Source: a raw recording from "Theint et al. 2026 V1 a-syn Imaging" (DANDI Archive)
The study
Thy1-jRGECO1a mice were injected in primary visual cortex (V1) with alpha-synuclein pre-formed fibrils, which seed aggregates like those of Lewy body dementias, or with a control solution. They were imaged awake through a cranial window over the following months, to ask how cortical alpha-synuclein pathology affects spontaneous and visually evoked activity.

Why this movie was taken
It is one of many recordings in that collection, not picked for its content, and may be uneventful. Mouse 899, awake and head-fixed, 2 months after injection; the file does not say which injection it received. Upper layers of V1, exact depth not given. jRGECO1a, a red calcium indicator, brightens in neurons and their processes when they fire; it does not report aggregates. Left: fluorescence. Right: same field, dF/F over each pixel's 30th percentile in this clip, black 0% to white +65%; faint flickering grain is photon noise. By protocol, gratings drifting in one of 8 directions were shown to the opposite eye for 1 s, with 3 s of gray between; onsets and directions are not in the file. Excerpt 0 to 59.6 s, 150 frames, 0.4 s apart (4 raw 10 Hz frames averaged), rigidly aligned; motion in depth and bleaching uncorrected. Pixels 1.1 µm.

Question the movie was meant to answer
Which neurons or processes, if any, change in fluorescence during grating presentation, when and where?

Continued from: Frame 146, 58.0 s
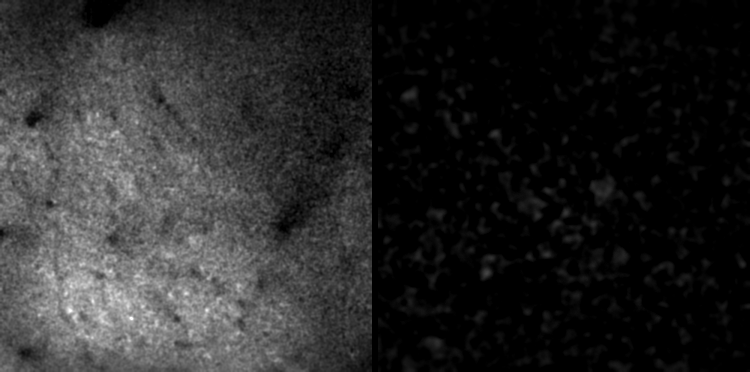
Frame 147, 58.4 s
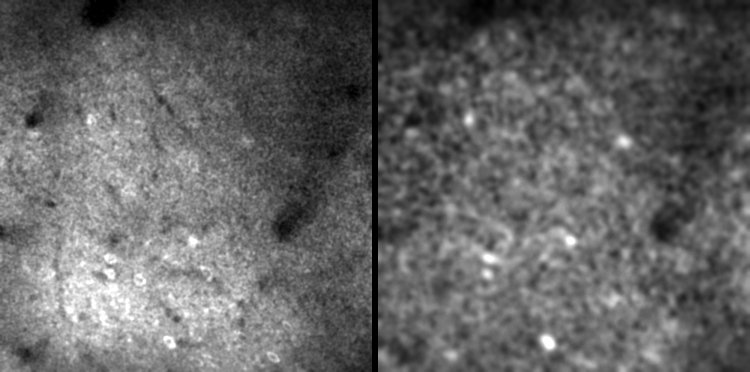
Shared drive returns: the silence at 58.0 s is replaced within 0.4 s by neuropil calcium nearly 30% up almost everywhere, weakest at the trunk and in the dim upper tissue. Synaptic and spike-driven calcium can load dendrites and axons this quickly, and resting structure matches the frame before, so a change of plane does not account for it. Several ringed somata stand out in the lower tissue. Some of these rings show little dF/F, so they reflect indicator content rather than new spikes.

A smaller set is strongly raised: one ringed neuron near the lower edge, at the site active at 45.6 and 48.8 s, two neighbours in the brightly labelled tissue, a compact mid-field source, one near the small upper vessel and another at the edge of the dim tissue. They were near baseline 0.4 s earlier, so they have probably just fired.

The pulse comes 1.6 s after the one at 56.8 s, too soon for the next grating in a 4 s cycle, so at least one of the two is probably spontaneous or arousal-linked. No grating onset can be fixed from the movie.

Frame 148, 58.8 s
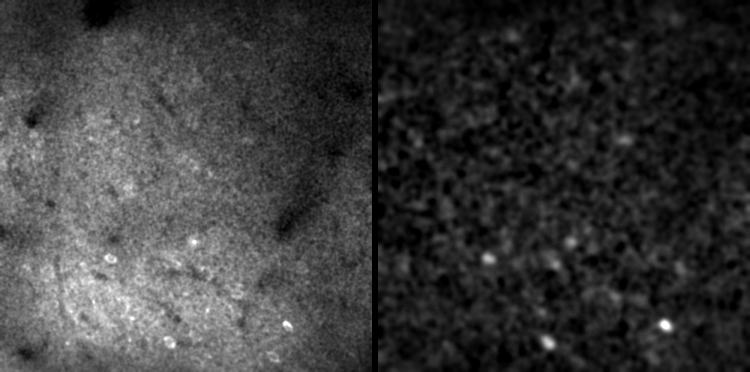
The shared pulse is brief: neuropil calcium loses more than half of its rise within 0.4 s, ending only slightly raised. This is within reach of calcium clearance and the fast decay of jRGECO1a in Thy1 mice, so synaptic drive has probably stopped. Vessels and resting outlines keep their form, so the loss is not attributable to a change of plane.

Some neurons outlast the neuropil. The ringed neuron near the lower edge and one of the two bright-tissue neighbours stay clearly raised, while the mid-field source is weaker, as expected if the cells fired for different times before clearing calcium. The other neighbour and the source by the upper vessel are lost or faint.

One soma well below the trunk, not evident at 58.4 s, becomes the brightest in the field. Its dF/F far exceeds that of a nearby ringed cell, which stays near baseline, so a new spike burst is the likely cause. The same site was active at 7.2 and 27.2 s, so this neuron fires repeatedly.

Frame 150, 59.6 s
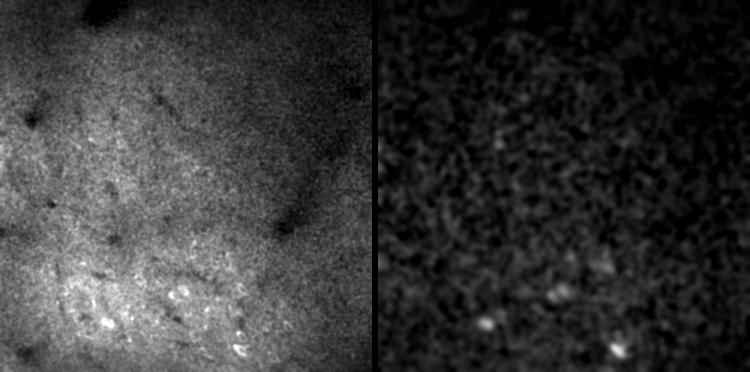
The network ends the recording mostly quiet, with firing confined to a few neurons. Neuropil calcium, already low at 58.8 s, sinks further at 59.2 s, to near baseline almost everywhere, and recovers only slightly at 59.6 s. Waning synaptic drive, followed by calcium clearance, explains this without a change of plane.

The soma below the trunk dims in place at 59.2 s and is nearly gone at 59.6 s, a stepwise fall over 0.8 s that fits a spike burst followed by clearance. At 59.6 s other lower neurons are raised: an adjacent pair, a compact cell in the brightly labelled tissue and a crescent-shaped cell near the lower edge. The crescent lies where one neuron has fired again and again, at 2.4, 6.4, 10.0, 28.4, 34.0 and 53.6 s among others, and its bright rim around a dimmer centre marks cytoplasmic indicator.

Without grating times, this turnover cannot be separated from spontaneous activity.

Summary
In V1, thalamic and local input excites sparse, tuned pyramidal neurons; their spikes admit calcium, which jRGECO1a reports in somata, while diffuse neuropil signal pools many dendrites and axons. Here the network alternated between brief shared neuropil pulses and lulls. It began quiet at 0 s, then rose near 2.0, 4.8, 13.2, 16.8 and 24.8 s, and most strongly from 38.0 to 41.2 s, reaching about 39% at 40.8 s. It fell silent from 42.0 to 44.0 s, and separate pulses followed from 52.8 to 58.4 s. Different neurons stood out in turn: one soma at 12.4 and again at 54.4 s, two neighbours at 20.0 s, mid-field cells at 38.0 to 38.8 s, and lower cells at 45.6 to 49.2 s. One lower neuron fired in at least six separate bouts. By 59.6 s the neuropil was nearly quiet. Abrupt falls, as at 41.6 s, fit the 110 to 180 ms half-decay reported in Thy1-jRGECO1a mice (PMC6181368). Vessels and resting outlines stayed stable, so no large depth motion is needed, though shifts of a few µm cannot be excluded.

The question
Partly. The neuropil probably contains a grating response: its strongest period is 4.0 s, the protocol's cycle, and its average rise peaks 0.8 to 1.2 s into each 4 s bin counted from the start (4.8, 16.8, 24.8, 40.8, 56.8 s), about 7% above trend. Shuffling within cycles rarely gives as much (p about 0.005). The rises are broad. Vessels gain less than the tissue around them, but not nothing, because scattered light reaches them. Off-phase pulses at 6.0, 38.8 and 58.4 s are more likely spontaneous or arousal-linked. Individual somata, mostly in the lower tissue and at mid-field, show no detectable common lock to the cycle, as differing direction tuning or spontaneous firing would give. Without onsets and directions, no single event can be assigned to a grating, and nothing here bears on alpha-synuclein.

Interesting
Somatic and neuropil activity can separate. At 20.0, 31.2 and 49.2 s a few somata are strongly raised over quiet neuropil, whereas at 4.8 s neuropil rises with few dominant cells. Sparse recurrent firing and broad subthreshold-to-spiking input could differ this way. I am moderately sure. Fast volumetric imaging would test it.

Some neurons fire together repeatedly. Two lower neurons are active at 0.8 s, at 45.2 to 46.0 s and at 48.8 to 49.2 s (correlation 0.6); another lower neuron and an upper source coincide at 2.4, 6.4 and 34.0 s (0.5). They could share tuning or belong to ensembles. I am fairly sure of the repeats, unsure of their cause. Aligned grating trials, plus correlations during gray screen, would test it.

Some shared pulses come too often for the grating cycle, notably from 52.8 to 58.4 s. Arousal or running could add drive between stimuli. I have low confidence in this. Treadmill and pupil recording, with a calcium-insensitive second fluorophore to exclude small motion, would test it.

